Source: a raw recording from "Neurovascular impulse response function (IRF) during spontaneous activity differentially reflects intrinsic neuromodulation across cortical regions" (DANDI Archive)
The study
The authors image the dorsal cortex of awake, head-fixed mice with a wide-field microscope during spontaneous activity, and ask whether the coupling between neuronal activity and blood vessels depends on neuromodulators and arousal, and whether it differs across cortical regions.

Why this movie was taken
It is one of many resting-state recordings, not chosen for its content, so it may be uneventful. Male Thy1-jRGECO1a mouse, 131 days old, with the GRAB-NE sensor; no stimulus. One of two imaged hemispheres is shown, front up, midline at left (the picture may be rotated or mirrored). Four simultaneous panels of the same field, left to right: neuronal calcium (-5.1 to +7.9% dF/F), norepinephrine (-6.4 to +2.3% dF/F), total hemoglobin, i.e. blood volume (-1.6 to +4.0 uM), and deoxyhemoglobin (-6.4 to +5.0 uM); brighter means more. Imaged at 10 Hz, 2 frames averaged, so 0.2 s per frame; 188 frames, 0 to 37.4 s from the clip's start (frames 189-564 of 6000). Spatially smoothed change-from-baseline data; black is outside the brain mask. Single cells are not resolved; vessel outlines or dimming in panels 1-2 can be artefacts. No motion or bleaching correction by the clip makers. No behaviour traces given; scale not recorded.

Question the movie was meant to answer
How do calcium, norepinephrine, blood volume and deoxyhemoglobin vary over time and across the cortex during spontaneous activity, and how are they related?

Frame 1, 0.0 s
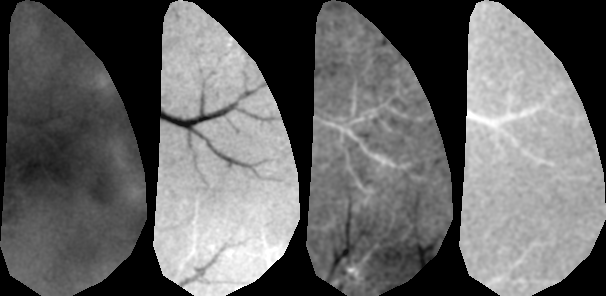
The dorsal cortex here is a coupled neural and vascular system. Thy1-jRGECO1a reports calcium, and so pooled spiking and neuropil activity, in excitatory neurons. GRAB-NE reports norepinephrine, released mainly by locus coeruleus axons whose firing tracks arousal. In other work, active neurons and astrocytes dilate arterioles within about a second or two; blood volume rises, and inflow that exceeds oxygen use washes out deoxyhemoglobin, while norepinephrine can constrict vessels. The recording asks how these signals covary across regions without a stimulus.

At this moment the cortex looks fairly quiet. Neuronal calcium is low in its range, lowest in medial mid-cortex, with slightly more active patches along the lateral edge. Norepinephrine sits in the upper part of its range, near baseline, and somewhat higher posteriorly. Deoxyhemoglobin is raised by about 1.4 uM in tissue, most strongly in a tree converging on the midline, probably a vein draining toward the sagittal sinus; its dark outline in the GRAB-NE panel is probably hemoglobin absorption. Tissue blood volume is about 0.6 uM above baseline, so the cortex holds slightly more blood but less oxygenated hemoglobin than at baseline. Straight posterior vessels hold less than baseline without a matching deoxyhemoglobin loss; they could be narrowed arteries or dural vessels, which one frame cannot settle.

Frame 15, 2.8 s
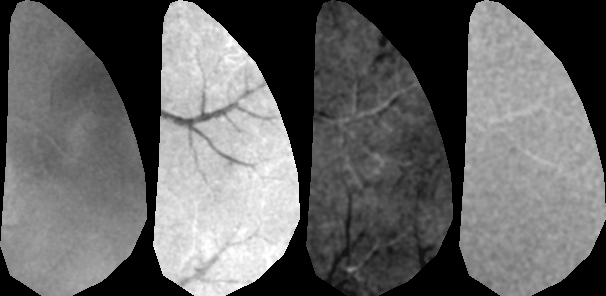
The cortex shows a first local neurovascular response, then loses blood as its neurons become active again. Excitatory neurons activate broadly at 0.6 to 0.8 s, most in posterior cortex and in medial mid-cortex, the quietest area before, with a band reaching toward the lateral end of the central vein; this is gone by 1.4 s. Blood volume peaks at 1.4 to 1.6 s, about 0.7 s later and mostly around the central vein, in a regional pattern resembling that activity, while deoxyhemoglobin falls everywhere until 2.0 s. Activity-driven dilation and washout fit, although deoxyhemoglobin had begun falling by 0.2 to 0.4 s, so earlier inflow contributes.

At 2.2 to 2.4 s frontolateral and medial mid-cortex neurons fall quiet while posterolateral neurons stay more active. By 2.8 s the balance reverses: calcium rises broadly, most medially and posteriorly, GRAB-NE climbs after a dip, blood volume drops below baseline and deoxyhemoglobin partly recovers. An arousal-linked norepinephrine release constricting vessels would fit, but the drop is very fast, and paired dark and bright vein edges suggest tissue movement. The GRAB-NE dip and rise also mirror blood volume, so hemoglobin absorption may contribute. The straight posterior vessels stay below baseline throughout.

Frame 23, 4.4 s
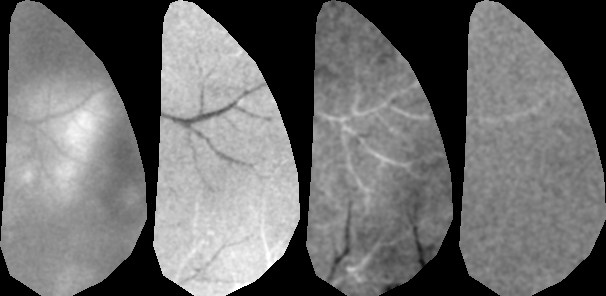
Excitatory neurons first fall quiet across the hemisphere, then fire a strong regional burst. The broad calcium rise of the last note proves brief: calcium bottoms out near 3.4 s. By 3.8 s a small medial patch and a faint lateral band become active, and by 4.2 s activity is intense beside the lateral central vein. At 4.4 s it extends posteriorly and medially while frontal and far-lateral cortex stay low, so a restricted network, probably including somatosensory cortex, is recruited rather than the whole cortex.

At 3.6 s, just before the burst, the midline end of the central vein abruptly loses total hemoglobin for one frame. In other work large draining veins lose blood at the onset of locomotion, before cortical vessels fill [PMC11931294], so the mouse may have moved; image shift could also contribute.

GRAB-NE peaks near 3.0 s and falls unevenly through the burst, so its rise precedes the burst without proving a cause. Deoxyhemoglobin peaks in the veins near 3.4 s, then washes out as blood volume recovers. This refilling starts before the burst and about 0.6 to 1 s after the broad activity of 2.8 s, which may drive it; any response to the burst should come later. The straight posterior vessels still hold little blood, and their mirrored GRAB-NE brightness supports hemoglobin contamination there.

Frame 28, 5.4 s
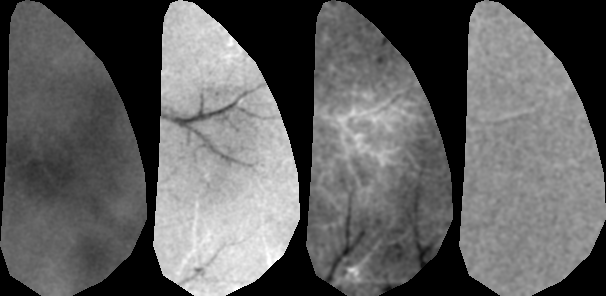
The burst ends and blood arrives where it occurred, a more localized response than the one near 1.5 s. Excitatory neurons fall silent quickly: calcium is mostly gone by 4.8 s and low across the hemisphere by 5.4 s, lowest in medial mid-cortex. That is probably a synchronized pause, since the deepest quiet does not coincide with the most blood-filled tissue, as hemoglobin absorption alone would predict.

From 4.8 s blood volume rises around the central vein and just behind it, and by 5.2 s a fine mesh of vessels has filled, overlapping the burst area while frontal and far-lateral cortex stay low. The delay of roughly half a second to a second and the fine branching fit dilating pial arterioles, though the mesh could include other small vessels. Deoxyhemoglobin shows no clear regional change, so no local washout is visible.

Norepinephrine shows no new surge; its slight dimming over the filled region probably reflects hemoglobin absorption. The local match favours burst-driven dilation over a hemisphere-wide arousal effect.

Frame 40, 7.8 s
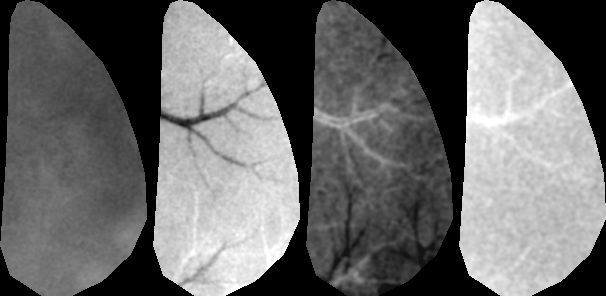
The cortex passes the burst-linked blood on into its veins, then loses volume. By 5.8 s the fine mesh around the central vein has largely emptied, while the venous tree fills and stays full, as expected when blood moves from small vessels into draining veins. From 7.0 s tissue volume falls, most in posterior and lateral cortex, to a sharp minimum at 7.6 s, and is already recovering at 7.8 s. The straight posterior vessels fall with the surrounding tissue and show no separate refilling. So brief a loss need not mean constriction.

Excitatory neurons fire only a brief patch beside the lateral central vein at 5.8 s and a weak posterolateral one near 7.0 to 7.4 s, then a modest broad rise at 7.6 s; no comparable mesh follows.

Deoxyhemoglobin peaks at 6.2 s, is low everywhere at 7.0 s and climbs again by 7.8 s, just after volume falls. These swings span the hemisphere, so they don't show local washout after the burst; pulsation or movement may contribute. GRAB-NE flares across the hemisphere at 7.6 s, but for a single frame and exactly when volume is lowest, so reduced hemoglobin absorption or movement fits better than a norepinephrine surge.

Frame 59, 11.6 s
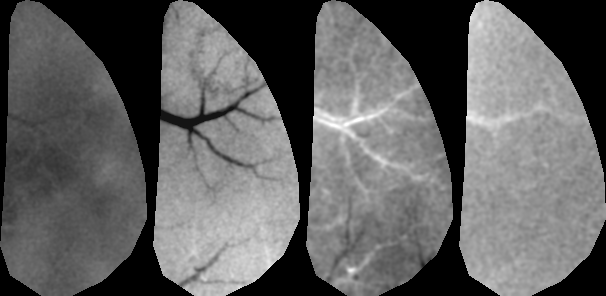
The cortex ends this interval holding more blood with less deoxyhemoglobin, so it has probably gained oxygenated blood, but by fluctuating rather than steadily. Blood volume recovers by 9.0 s, drops sharply at 10.4 s, most posteriorly, then refills across the hemisphere. From 10.4 to 10.8 s deoxyhemoglobin rises together with volume and the veins brighten, suggesting venous pooling; by 11.6 s volume is still higher while deoxyhemoglobin has fallen, as fresh inflow would produce. The straight posterior vessels gain blood mainly with the tissue around them.

Excitatory neurons fire no focal burst. They activate broadly at 8.6 to 8.8 s, posteriorly and medially as well, and more weakly at 10.4 and 11.4 s, with lateral and posterolateral patches at 9.0 and 11.0 s; between these, medial mid-cortex is mostly quiet. Volume rises little after the 8.8 s activity and in a different pattern, so local activity poorly explains these swings.

GRAB-NE peaks at 10.6 s as volume is recovering from its minimum and is low by 11.4 to 11.6 s. Falling norepinephrine might be relaxing vessels, but the signal opposes volume and shows dark veins, so hemoglobin absorption probably contributes.

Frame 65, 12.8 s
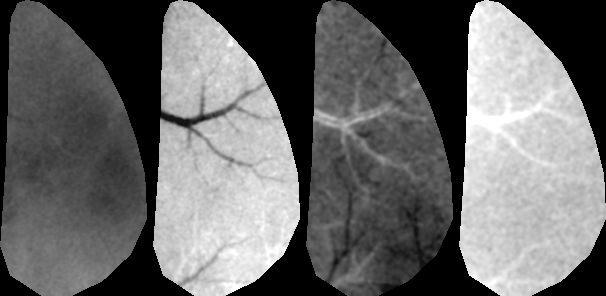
Excitatory neurons across frontal and medial cortex abruptly pause together, while the cortex loses oxygenated blood. Medial mid-cortex is already quiet by 11.8 to 12.0 s. At 12.2 s calcium plunges across most of the front and middle, largely sparing posterior and far-lateral cortex. By 12.4 s frontal and lateral neurons have rebounded while medial mid-cortex lags, so the pause lasts about 0.2 s; activity then evens out and weakens. This resembles a synchronized down state, as seen in quiet wakefulness. The regional pattern argues against a lamp flicker, and the speed is possible for this indicator, whose half-decay in Thy1-jRGECO1a neurons is about 0.15 s [PMC6181368].

Blood volume starts falling before the pause, most posterolaterally, so the pause can't have started it. Deoxyhemoglobin stays low until 12.4 s, then climbs hemisphere-wide, strongest in the central vein, suggesting reduced arterial supply with continuing oxygen use. Pressure swings would also fit. The oxygenated gain at 11.6 s was thus transient.

GRAB-NE rises as volume falls, so reduced hemoglobin absorption may contribute; norepinephrine-driven constriction remains possible but unproven.

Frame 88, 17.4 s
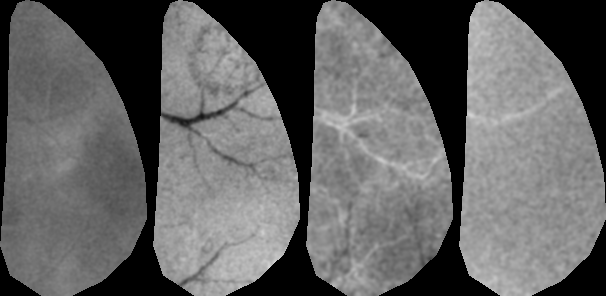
The cortex quickly reverses its loss of oxygenated blood, loses it again and ends refilled, while its neurons pass from widespread quiet to small local events and then a broad rise. By 13.4 to 13.6 s blood volume has risen and deoxyhemoglobin fallen; the opposite follows by 14.4 to 15.0 s, then volume climbs to 17.4 s as the veins fade. Deoxyhemoglobin peaks about every 2 s here, slower than a mouse breathes but faster than the 0.05 to 0.25 Hz usually assigned to vasomotion [PMC12361817], so the origin of these hemisphere-wide swings is open.

Excitatory neurons are quietest at 13.6 s in medial and frontolateral cortex. At 14.0 to 14.6 s lateral and posterior cortex become more active while those areas stay silent, the pattern seen at 2.4 s. A frontal patch follows at 15.8 s and a small lateral focus at 16.6 s. From 16.8 to 17.4 s activity broadens into medial mid-cortex, which peaks at 17.4 s, when blood volume is also high.

After 15.2 s, deoxyhemoglobin clears from the posterolateral venous branch before the anterior one, although the former stays blood-filled. Its territory may be receiving extra oxygenated blood, perhaps after the lateral activity, but this link is tentative.

GRAB-NE fluctuates from frame to frame without a clear trend: it is dim at 14.4 s but bright again at 14.8 s at similar volume. Its frontal vessel mesh is probably optical.

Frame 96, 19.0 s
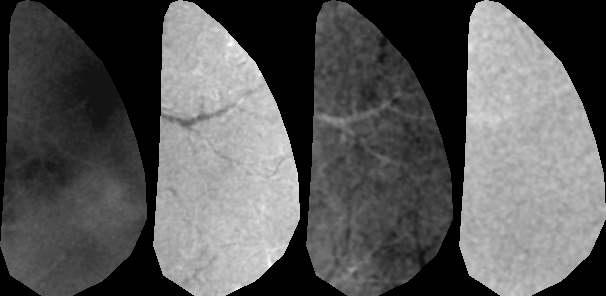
The cortex turns from oxygenated inflow to blood loss, while its excitatory neurons fall quiet region by region. The medial mid-cortex activity of 17.4 s is gone by 17.6 s, and calcium there is deeply low by 18.2 s. Frontolateral cortex follows from 18.2 to 18.4 s and is quietest at 19.0 s. Posterolateral neurons stay more active, with a patch at 18.2 to 18.4 s and a brief far-lateral one at 18.8 s, so this is not one hemisphere-wide down state.

Veins fill most around 17.6 to 18.0 s, and at 18.2 s their deoxyhemoglobin change falls below that of surrounding tissue, as oxygen-rich blood drains through. Tissue volume then drops everywhere, including posterolateral cortex, and deoxyhemoglobin jumps by 18.8 s. The loss begins within half a second of the end of the broad 16.8 to 17.4 s activity, so fading dilation may contribute, with reduced supply and continuing oxygen use; the regional silence does not map onto it.

GRAB-NE brightens mainly after 18.4 s, although volume was already falling. Norepinephrine release is therefore possible, but it comes too late to start the volume loss; hemoglobin and movement, suggested by bright lateral vessel edges, may contribute.

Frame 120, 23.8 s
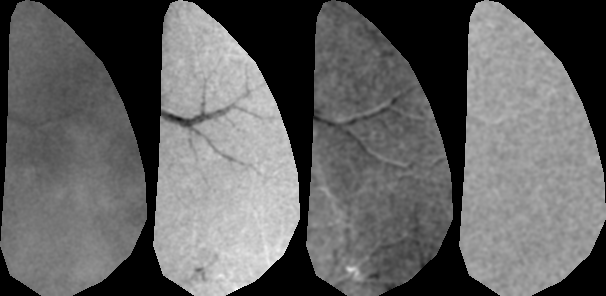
Excitatory neurons alternate between broad activation and regionally organized quiet. At 19.8 s calcium rises widely, most around the lateral central vein and medially behind it, while far-lateral cortex stays low. It fades by 20.6 s. By 21.2 to 21.4 s frontolateral and medial mid-cortex fall silent again as posterolateral neurons activate, repeating the 19.0 s pattern; this suggests a recurring network state. Activity then evens out, shifts to a far-lateral band and frontal patch at 23.0 s, and rises again from 23.6 s to become broad but modest by 23.8 s.

Deoxyhemoglobin falls from 19.8 to 20.6 s, within a second of the 19.8 s activity as delayed washout would predict, and blood volume rises slightly in a pattern that matches that activity, although the deoxyhemoglobin fall spans the hemisphere. Deoxyhemoglobin is higher again at 22.2 s and low at 23.0 to 23.4 s. A short medial posterior vessel segment brightens at 20.4 to 20.6 s, probably as part of the response, but no burst-like mesh follows.

GRAB-NE is dim at 20.6 and 23.4 s and brighter at 23.8 s. Norepinephrine may be rising, but paired vein edges in the volume signal suggest movement then, so that is uncertain.

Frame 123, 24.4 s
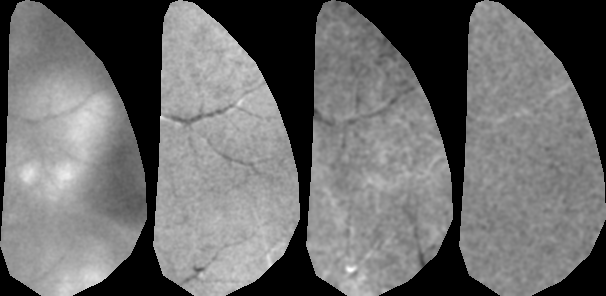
Excitatory neurons fire the second strong regional burst of this clip. From modest broad activity at 23.8 s, calcium jumps by 24.0 s in a medial focus behind the central vein, with weaker patches at that vein's lateral end and the posterior margin. By 24.2 s activity fills the territory between them and spreads in front of the vein; by 24.4 s the medial focus shrinks as a second, more lateral one strengthens. Far-lateral cortex stays quiet. This patterned recruitment probably involves limb somatosensory and motor cortex.

The central vein loses total hemoglobin at 23.8 to 24.0 s, falling below baseline as the burst begins, and partly recovers by 24.4 s. The same happened at 3.6 s before the first burst, and large draining veins do this at locomotion onset in other mice [PMC11931294]. Together with shifting vein edges this suggests the animal moved, though no behaviour trace confirms it and image shift exaggerates the effect.

Blood volume begins rising at 24.2 s, and by 24.4 s fine vessels fill behind the central vein, as at 5.2 s. Early arteriolar dilation is plausible, but quiet far-lateral cortex fills too, so a global component contributes. Deoxyhemoglobin falls only slightly.

GRAB-NE does not rise, so the norepinephrine rise suggested at 23.8 s was not sustained; movement and hemoglobin absorption may dim it.

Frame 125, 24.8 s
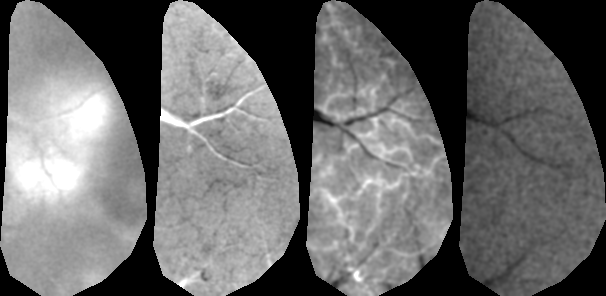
The burst strengthens and arterial filling spreads across the hemisphere. Excitatory neurons intensify at three sites, two adjoining medial foci and one at the central vein's lateral end, which pass the top of the calcium range by 24.8 s. The posterior-margin patch fades by 24.6 s and far-lateral cortex stays lowest, so recruitment remains selective, probably including limb and other somatosensory areas.

Blood volume fills a branching mesh around and behind the central vein at 24.6 s, then reaches frontal cortex by 24.8 s. Without a deoxyhemoglobin counterpart, these are probably dilating pial arterioles, supporting that reading of the 5.4 s mesh. Their reach into weakly active cortex suggests an added global drive.

Deoxyhemoglobin falls everywhere, while the central vein again loses total hemoglobin, after partly recovering at 24.4 s, and also deoxyhemoglobin. Washout alone would not empty it; movement-related pressure may be compressing it, as proposed for locomotion [PMC11931294], though image shift could contribute.

GRAB-NE brightens along this emptied vein, probably optically. A slight frontal tissue rise at 24.8 s, despite added blood, lasts one frame and is within the signal's usual jitter, so it is weak evidence for norepinephrine release.

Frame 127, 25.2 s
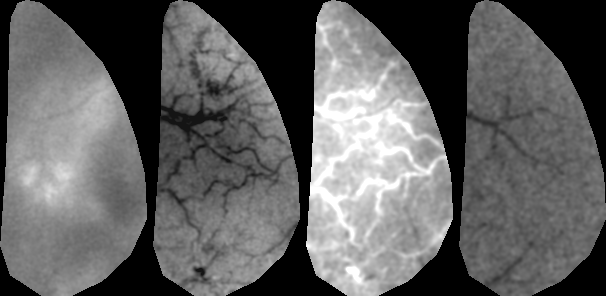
The burst winds down as its vascular response reaches its strongest yet in this clip. Excitatory neurons beside the central vein's lateral end quiet first, fading by 25.2 s, while the medial foci weaken but stay active and far-lateral cortex remains low.

A branching arterial network brightens sharply by 25.0 s and further by 25.2 s, about a second after burst onset, as neurovascular dilation would predict. It has no raised deoxyhemoglobin counterpart, so these vessels carry oxygenated blood. Volume is highest around and behind the central vein, near the active sites; branches crossing quiet far-lateral cortex may be upstream feeders dilating by conducted signals, besides any global drive.

The central vein refills within 0.2 s, too fast for dilation alone, supporting transient compression or movement at 24.8 s. Its deoxyhemoglobin stays low, consistent with oxygen-rich drainage.

GRAB-NE darkens along these same vessels, which is hemoglobin absorption. Dimming behind the vein probably is too, so norepinephrine there can't be judged; frontal tissue stays relatively bright.

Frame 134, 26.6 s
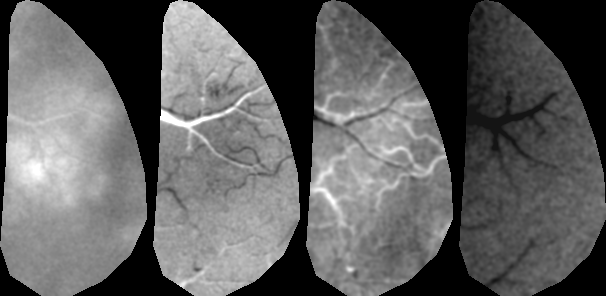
The first burst's vascular response peaks and subsides just as excitatory neurons begin another burst. Calcium has mostly faded by 25.4 s, when blood volume is highest around and behind the central vein, about 1.4 s after burst onset. This lag fits neurovascular dilation. The arterial mesh then narrows and dims through 26.6 s, though its posteromedial and lateral trunks stay filled.

Neurons reactivate at 26.0 s beside the vein's lateral end and at a medial focus. By 26.6 s activity is strong across medial cortex behind the vein, reusing part of the earlier network while far-lateral cortex stays quiet. Any vascular response to it should come later.

Deoxyhemoglobin falls sharply at 26.4 to 26.6 s, most in the veins and frontomedial cortex. Delayed washout may contribute, but the central vein also loses total hemoglobin, as at 24.8 s, so compression or movement-related pressure probably recurs.

GRAB-NE brightens along that vein and in tissue losing blood, so reduced absorption could explain it; norepinephrine release remains unproven.

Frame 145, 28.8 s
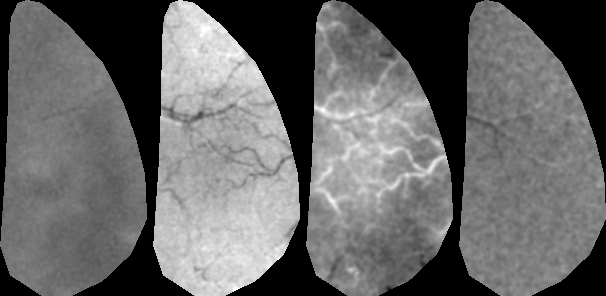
Excitatory neurons build the most intense burst so far, then fall silent together. Medial foci behind the central vein strengthen through 27.6 s, a separate lateral focus joins, and by 28.0 s activity reaches the frontolateral margin with a sharp border against quiet far-lateral cortex. It shrinks to the medial foci by 28.4 s and is gone by 28.8 s, probably in a synchronized pause.

GRAB-NE brightens to a peak at 28.4 s, most frontally, and is back to its 27.6 s level by 28.8 s as calcium collapses. It rises while deoxyhemoglobin recovers and central tissue stays blood-filled, so hemoglobin absorption explains it only partly and norepinephrine release is plausible. Movement is an alternative, and in other work widefield GRAB-NE responses to locomotion resembled those of GFP, which does not sense norepinephrine [PMC12119086].

Central tissue and its arteries remain filled while frontal and posterior cortex lose blood, suggesting local activity-driven dilation, perhaps against norepinephrine-linked constriction elsewhere, though this is unproven.

Deoxyhemoglobin is lowest frontomedially at 27.4 s, before the burst's peak and beyond its core, so washout from this burst alone cannot explain it; vein edges shift most at that moment, so the animal was probably moving.

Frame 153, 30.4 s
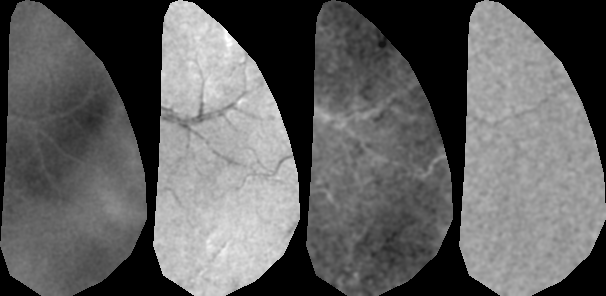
The vascular response near the last burst runs its course: arteries and tissue refill, blood moves into the veins, and the cortex then empties. After thinning to a low at 28.2 to 28.4 s, tissue volume behind the central vein rises again to 29.0 to 29.4 s, a second or so after the calcium peak, fitting activity-driven dilation, while the already filled arterial mesh brightens only slightly. Deoxyhemoglobin rises at the same time rather than washing out, so venous filling must contribute. By 29.4 to 29.6 s the fine branches narrow while the central vein and a long posterior branch fill. From 29.6 to 30.2 s these veins show less deoxyhemoglobin than surrounding tissue, so oxygen-rich blood is draining. Volume then falls hemisphere-wide, and by 30.4 s deoxyhemoglobin is higher in tissue, as reduced supply would produce.

Excitatory neurons rebound briefly at two medial foci at 29.0 s, then medial and frontolateral cortex fall silent while posterolateral cortex stays more active, repeating the 19.0 and 21.4 s state.

GRAB-NE dims as the cortex fills and brightens sharply by 30.2 s as it empties, so hemoglobin absorption probably contributes here and may have at 28.4 s. Norepinephrine-linked constriction could hasten the emptying, but fading dilation may suffice.

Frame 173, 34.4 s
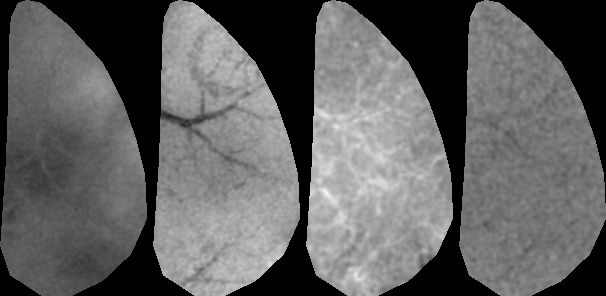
The cortex passes from a low-supply state into oxygenated refilling that follows a broad, modest activation. As volume stays low after the emptying, deoxyhemoglobin rises by 31.0 s and stays high through 32.4 s, most in the central vein, fitting reduced inflow with continuing oxygen use. Volume fluctuates near 32.6 to 33.0 s, then climbs steadily from 33.8 s; by 34.4 s an arterial mesh fills around and behind the central vein while deoxyhemoglobin falls hemisphere-wide, consistent with dilation and washout.

Excitatory neurons pause widely at 31.4 s, and medial mid-cortex is still deeply quiet at 32.4 to 33.0 s. From 33.2 to 33.8 s posterior, posterolateral and medial cortex activate together, peaking at 33.4 to 33.6 s while frontal and far-lateral cortex stay low. Medial cortex quiets by 34.4 s as a frontolateral patch appears. The mesh fills about 0.8 to 1 s after that activation and in a similar pattern, so weaker activity than a burst probably can recruit it, though volume also rises hemisphere-wide.

GRAB-NE dims from 32.0 to 33.0 s, recovers fully by 33.4 s, then dims with the filling. Norepinephrine therefore shows no sustained fall before the vessels fill, and the later dimming with a dark frontal mesh at 34.4 s is probably largely absorption.

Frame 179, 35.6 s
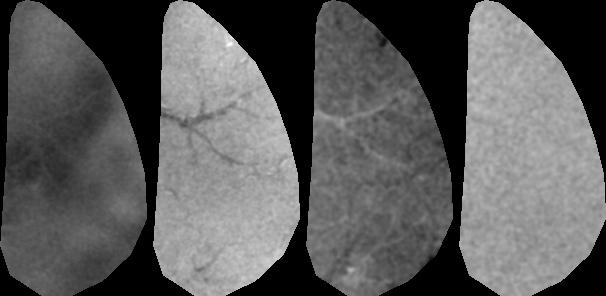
The cortex repeats the 29.0 to 30.4 s sequence: arteries empty into veins, oxygen-rich blood drains, then supply falls. The arterial mesh thins from 34.6 s while the central vein and its branches stay filled. Their deoxyhemoglobin change drops below that of tissue through 34.8 to 35.0 s. Volume then falls hemisphere-wide and deoxyhemoglobin climbs until veins and tissue match at 35.6 s, fitting reduced inflow with continuing oxygen use. Only the modest activation of 33.2 to 33.8 s came first, so the cycle does not require a strong burst.

Excitatory neurons fire a compact posterolateral patch at 34.6 to 34.8 s, gone by 35.0 s. No local filling follows within a second. By 35.6 s medial and frontolateral cortex are silent while posterolateral cortex stays more active, the recurring state of 19.0, 21.4 and 30.4 s.

GRAB-NE brightens by 35.2 s, then dims again by 35.6 s although volume keeps falling. That timing fits neither absorption by blood volume alone nor a sustained norepinephrine release, and emptying had already begun, so a norepinephrine-linked constriction is not supported here.

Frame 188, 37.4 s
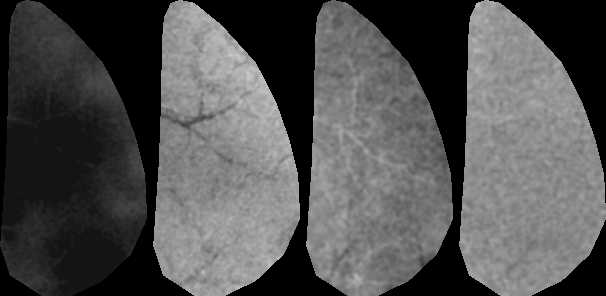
Excitatory neurons end the clip in a very deep, abrupt fall in activity as the cortex refills with oxygenated blood. The posterolateral bias fades by 36.4 s and activity evens out by 36.8 s. Medial mid-cortex and a posterior patch quiet at 37.0 to 37.2 s, and in the last frame, 37.4 s, calcium there drops to the bottom of its range, while far-lateral and posteromedial neurons stay less suppressed. This resembles the synchronized down state of 12.2 s with more posterior involvement, but its duration and recovery cannot be seen. Volume was already rising, so the pause cannot have started the refilling.

Deoxyhemoglobin climbs to 36.4 s, most frontally and in the central vein, while volume is low, fitting low supply. By 36.8 s tissue deoxyhemoglobin falls but the vein's stays high; the vein clears by 37.4 s, as delayed drainage would predict. Branches lacking a deoxyhemoglobin counterpart fill without a preceding strong burst.

GRAB-NE peaks at 36.2 s and dims from 36.8 to 37.0 s at similar volume and falling deoxyhemoglobin. Absorption explains that poorly, so norepinephrine may have fallen, but one-frame steps of this size occur throughout the clip and refilling had already begun.

